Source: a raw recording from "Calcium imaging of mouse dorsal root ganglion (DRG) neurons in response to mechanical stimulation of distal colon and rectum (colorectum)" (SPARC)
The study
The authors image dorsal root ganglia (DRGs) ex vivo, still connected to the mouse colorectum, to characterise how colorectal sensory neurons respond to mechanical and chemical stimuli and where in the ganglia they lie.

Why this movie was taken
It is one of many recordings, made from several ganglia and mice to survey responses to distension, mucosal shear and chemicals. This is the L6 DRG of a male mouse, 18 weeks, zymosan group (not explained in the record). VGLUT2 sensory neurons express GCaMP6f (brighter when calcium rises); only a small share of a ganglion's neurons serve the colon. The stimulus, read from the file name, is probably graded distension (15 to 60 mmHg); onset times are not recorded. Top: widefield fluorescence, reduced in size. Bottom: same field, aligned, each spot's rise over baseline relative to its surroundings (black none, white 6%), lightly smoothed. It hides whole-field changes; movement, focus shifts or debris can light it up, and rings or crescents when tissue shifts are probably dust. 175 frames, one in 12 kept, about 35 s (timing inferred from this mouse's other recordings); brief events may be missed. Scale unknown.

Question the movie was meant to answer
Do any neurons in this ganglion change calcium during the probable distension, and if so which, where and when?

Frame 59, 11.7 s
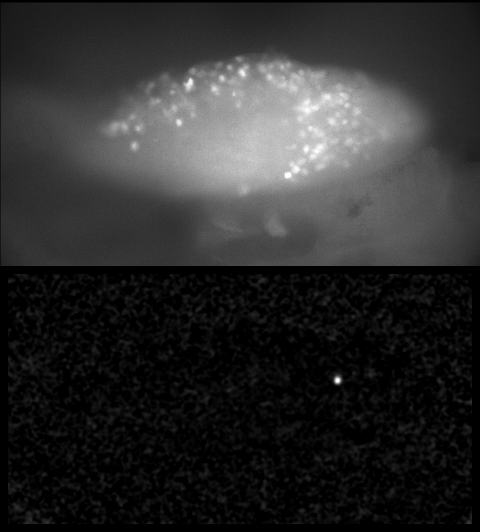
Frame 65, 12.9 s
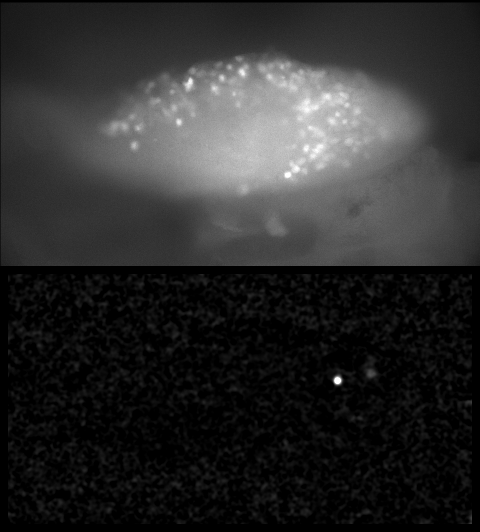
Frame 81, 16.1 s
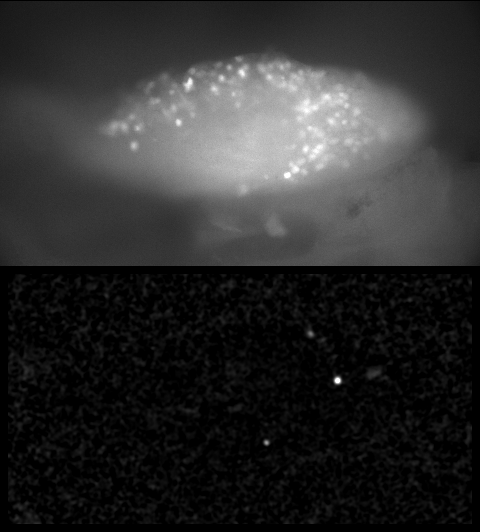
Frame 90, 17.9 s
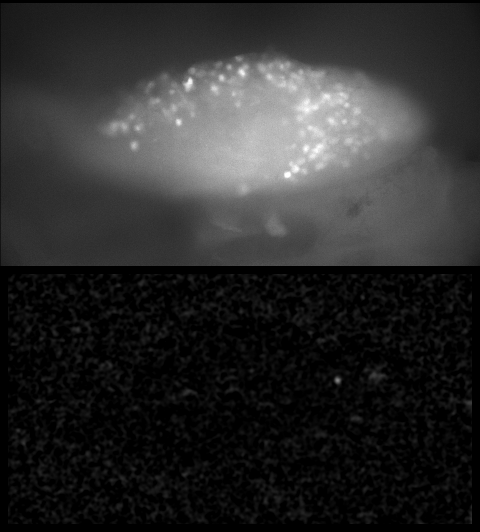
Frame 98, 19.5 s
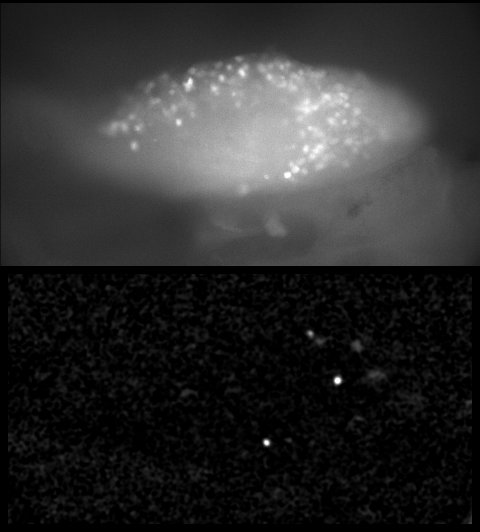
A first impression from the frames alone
The best step-locked neuron weakens over repeated displacements, although pressure probably rises. This soma saturates the display for nearly all of the first displaced period, declines within the second, is modest in the third and only partly recovers in the fourth. It goes quiet after each return. A plain pressure encoder should grow with rising pressure. The opposite trend fits fatigue, incomplete recovery in gaps of about 1.5 s, sensitivity to a range of gut-wall movement exceeded at higher pressure, or pressure steps that do not in fact rise.

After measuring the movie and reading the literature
One gut-sensing neuron weakens across stretch steps
In one recording a single sensory neuron brightened most during the first of four probable gut-stretch steps and less in the later ones, was silent in another probable stretch recording, yet brightened strongly when fluid flowed along the gut lining; why is untested.

A neuron that encodes pressure should brighten more as the gut is stretched more. In this run, one of eight active somata does the reverse over the first three steps. Its rise over its surround averages 13.1, 8.2, 4.2 and 4.5% in four displaced periods. The fourth is truncated and partly recovers, peaking at 8.0%. The first three keep their order with every region size, with or without extra alignment or surround subtraction, in each third of the frames, in equal early windows, and after subtracting the level before each step. Thirty-four resting neighbours barely change, and the spot neither moves nor saturates. The raw data were thinned twelvefold, so spikes are lost, but a mean trend over seconds is not made by thinning.

The cause is untested. Pressure, flow, onset and order of runs are unknown, and no equal-pressure repeat exists. The only repeat that tests this cell, run 4d with the same field and focus, does not reproduce the decline: the cell is silent in all four steps (means at most 0.3%). In mucosal shear it reaches 15%. Thus it is sensitive to flow, and its distension response is unreliable. Another soma, B, gives its largest response in step 4 in both runs, so stretch probably rose and reached the gut.

I favour, at about 40%, a flow- and stretch-sensitive afferent whose distension response runs down. Close behind, about 33%, is a flow cell driven by fluid entering the gut: the first step has an unusually slow brightness change (about 2.6 s) and the largest response. Sustained activity and the clear second response weigh against pure flow. Against run-down stand the recovery in step 4, no mean decline within step 1 (13.0 and 13.2% in its halves), silence in 4d and activity before any stimulus (3.0%). Changed mechanical coupling remains possible (15%).

Decline over the first three steps is a minority pattern: 1 of 8, 1 of 6 and 2 of 8 active spots in three distension runs of this ganglion, all weak except this cell. I claim nothing about a cell class, the zymosan treatment or other mice.

In the parts read, the source paper gives the 15-60 mmHg protocol, classifies cells by presence of responses and cautions against reading GCaMP6f magnitude as activity. Run-down of colonic afferents to repeated distension is known from whole-nerve recording (PMC4220011). What is left is one single-cell example with short rests and preserved response to flow. Timestamped pressure and flow, shuffled steps and longer rests would decide.

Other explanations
1. Flow cell driven by fluid entering the gut, about 33%. For: N is strongest in step 1, whose brightness change lasts about 2.6 s (frames 57-70) against 1-2 frames in steps 2-4 and in 4d step 1; N is active in shear, silent in 4d. Against: still 11-13% at frames 78-80, and a second response after an abrupt change. Flow was not measured.
2. Changed coupling of the receptive field (slack, contraction, cannula, range of movement exceeded), about 15%. For: silence in 4d, partial recovery in step 4. Against: B still responds.
3. Ongoing activity that happens to coincide with steps, about 6% overall; more plausible for steps 3-4, given 3.0% bumps before the stimulus.
4. Pressure steps do not rise, about 4%. Against: B is largest in step 4 in both runs; protocol 15, 30, 45, 60 mmHg, 5 s each.
5. Indicator saturation or calcium handling rather than firing, about 2% as sole cause.
6. Bleaching, defocus, misalignment, display saturation: below 1%.

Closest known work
Nearest: PMC4220011 (opened, keyword passages): whole-nerve colonic (splanchnic) response to repeated 0-80 mmHg distension, 60 s, 9-min intervals. Second and third responses are smaller, stable by the fourth to sixth; larger run-down without NaV1.9. Same: decline of colonic afferent response over repeated distension. Different: whole nerve, same pressure, long rests. Left as new: one L6 soma, 1.5-s gaps, probably rising pressure, silent in another distension run but active in shear.
PMC6513768 (opened in large part): same preparation and classes; prefers spikes over amplitude; no run-down in the parts read.
PMC7991386 (opened): source method, as above.
PMC3791392 (opened, keywords): stretch imaging at colonic afferent endings with mucosa removed; repeated stretch not addressed in the passages read.

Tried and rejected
Rejected as causes of the decline: bleaching, defocus, misalignment, display saturation, ROI size, surround subtraction, temporal subsampling, calcium left over from the previous step, and the truncated fourth step. Withdrawn from my first report: that no other spot in other movies declined (a check finds three weak ones), and that N declines inside step 1 (its two halves are equal). Brightness was not used to order the runs, since each movie is scaled separately. Lyr2_2d is not a replicate for N; the L1 movie was not used. The eight literature searches found no single-cell report of this; that is absence in a search, not proof.

